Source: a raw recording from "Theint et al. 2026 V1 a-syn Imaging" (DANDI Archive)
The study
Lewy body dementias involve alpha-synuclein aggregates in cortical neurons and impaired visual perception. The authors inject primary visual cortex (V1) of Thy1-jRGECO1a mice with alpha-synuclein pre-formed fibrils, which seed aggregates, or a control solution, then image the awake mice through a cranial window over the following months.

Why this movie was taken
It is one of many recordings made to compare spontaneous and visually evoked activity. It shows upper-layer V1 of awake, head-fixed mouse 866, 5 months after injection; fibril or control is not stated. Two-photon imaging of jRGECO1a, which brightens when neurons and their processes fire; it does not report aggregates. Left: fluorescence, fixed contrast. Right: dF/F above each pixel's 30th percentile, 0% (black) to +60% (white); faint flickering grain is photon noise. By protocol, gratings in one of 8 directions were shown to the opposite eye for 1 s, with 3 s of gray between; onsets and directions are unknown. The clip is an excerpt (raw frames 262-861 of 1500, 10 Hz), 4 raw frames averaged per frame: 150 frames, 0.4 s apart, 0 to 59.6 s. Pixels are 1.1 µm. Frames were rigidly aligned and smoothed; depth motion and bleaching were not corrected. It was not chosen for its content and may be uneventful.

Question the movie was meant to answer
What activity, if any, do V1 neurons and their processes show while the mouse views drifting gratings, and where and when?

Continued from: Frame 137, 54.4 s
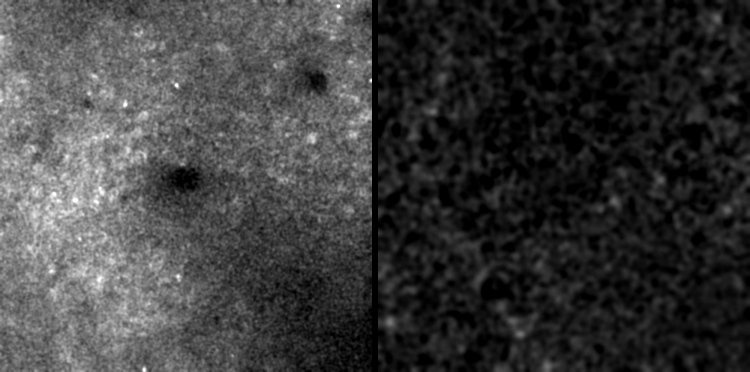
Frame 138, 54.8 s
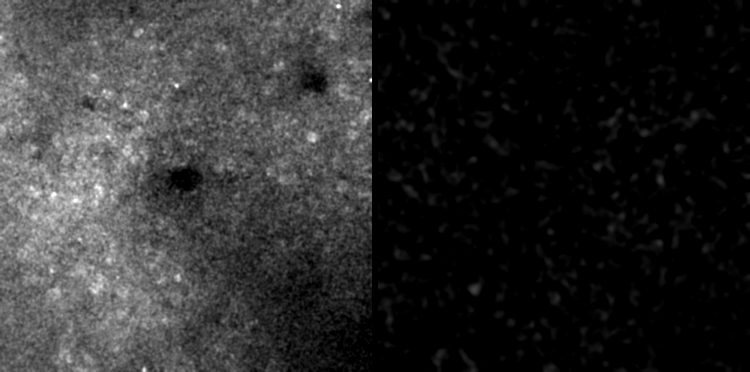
The neuropil response ends as fast as at 34.8 s, falling from its diffuse rise to near or below reference within 0.4 s across the whole field. The brief half-decay of jRGECO1a in these mice and the end of the stray screen light together account for so quick a fall. The tissue pattern matches neighbouring frames as well as usual, so there is no sign that the plane has shifted; the fuller, darker look of the central vessel is what the loss of scattered light would give. A short response locked to the grating step, with no lingering activity afterwards, is the simplest reading.

No neuron clearly fires. The weak spots low in the field at 54.4 s are gone and those between the vessels have nearly faded, so they fail the persistence test. One faint compact spot appears in the lower-left tissue beside the former dark disc, which no longer stands out; it lies where the small structure was weakly active at 53.2-53.6 s and could be slight calcium entry.

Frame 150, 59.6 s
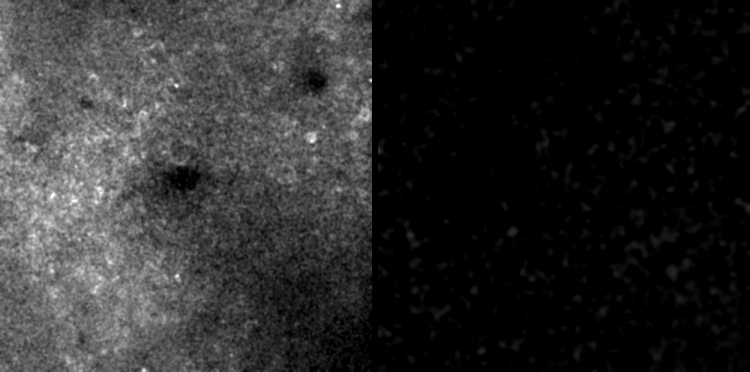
The network ends nearly silent after one last grating step that it hardly answers. dF/F is almost absent at 55.6 s, creeps up slightly from 56.4 s, is highest at 58.4 s, mostly in the dim right half, and returns near reference by 59.2-59.6 s. The peak lies exactly on the 4 s step, and the dark tissue and vessels gain as much as the bright tissue, so it is probably mainly stray screen light and not neuropil calcium. The slow creep before it is too weak to interpret.

Firing is sparse: the lower-field structure of 14.8-19.6 s is weakly active at 56.4 s, a spot low in the left tissue flashes at 58.4 s, and the left-edge structure shows faintly at 58.8 s. By 59.6 s a ring, probably a soma, emerges above the central vessel and the tissue pattern departs from its recent form, so focus has probably drifted a little.

Overall, the movie shows sparse firing, clearest near the right margin at 42.8-49.6 s, a recurring group activation off the grating rhythm, and neuropil responses to some gratings on a rhythm that stray light makes visible at every step.

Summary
Excitatory neurons in visual cortex integrate thalamic and local input. Spiking admits calcium, which brightens jRGECO1a; in Thy1-jRGECO1a mice the signal halves in 0.1-0.2 s (PMC6181368), so signals lasting seconds mean continued spiking. Three kinds of change appear. First, single neurons or processes fire sparsely: for example a pair about 190 µm apart at 8.0-8.4 s, the lower field at 14.8-19.6 s and 25.2-27.6 s, the lower-left tissue at 36.0-37.2 s, and, strongest, a right-margin structure at 39.6 s and in repeated bouts from 42.8 to 49.6 s. Second, much the same group of spots and the neuropil light together at 13.6-14.8, 23.6-24.8 and 43.6-44.4 s, off the grating rhythm. Third, the field brightens briefly at every 4 s step from 2.4 to 58.4 s. Part of that is equal in vessels, which hold no indicator, and in tissue, so it is probably stray screen light. At 2.4, 18.4, 34.4, 46.4 and 54.4 s the bright tissue clearly gains more than this, as neuropil calcium would. Depth motion may add to the group events, mainly at 24.4-24.8 s, but the tissue pattern gives no sign of it at 18.4, 34.4 or 42.4 s and little at 54.4 s. Resting fluorescence falls by roughly a tenth over the minute, probably bleaching, which exaggerates the late quiet in dF/F.

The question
Largely answered for timing. The 4 s rhythm never misses, and a spontaneous recording of the same field before a black screen shows no such rhythm. The rhythm itself is partly an optical artefact, but about a third of the steps carry an additional tissue response of under a second, so V1 neuropil probably responds to some gratings. Whether these share a direction is unknown, because directions and exact onsets are not given. No single soma is shown to be grating-driven. Sparse signals in compact structures, 7-13 µm across, are the clearest cellular activity. Nothing here can be attributed to fibrils.

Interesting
1. The flat flashes, about 6 raw units from vessel lumen to brightest tissue, could be mistaken for weak neuropil responses, and they inflate dF/F most in dim regions. Confidence is high that this part is not calcium, and moderate that its source is the screen. Subtracting the vessel signal, or a recording with the laser off, would test it.

2. The group that lights at 13.6, 24 and 43.6 s, including the upper, above-vessel, left-edge and lower-field spots, also lights together in the black-screen recording, so gratings are not needed. It may be an ensemble recruited by movement or arousal; fidgets change V1 activity in other work (PMC9512619). Movement to the same depth each time is the main alternative. Confidence is high for recurrence and low for cause. Pupil and running measurements with a calcium-insensitive reference label would separate these.

3. The right-margin structure fired for about 7 s with dips at 45.6 and 48.0 s, longer than a 1 s grating and without clear locking. I am confident that this was repeated spiking, because a single calcium load could not rebound. It was also bright at 24.8 s and 39.6 s.

4. The ring-like soma below the upper-right vessel never showed a clear transient. Many active spots are about its size, so they may be small somata or large dendrites cut across. Confidence is low; volumetric imaging could trace each spot to its cell.

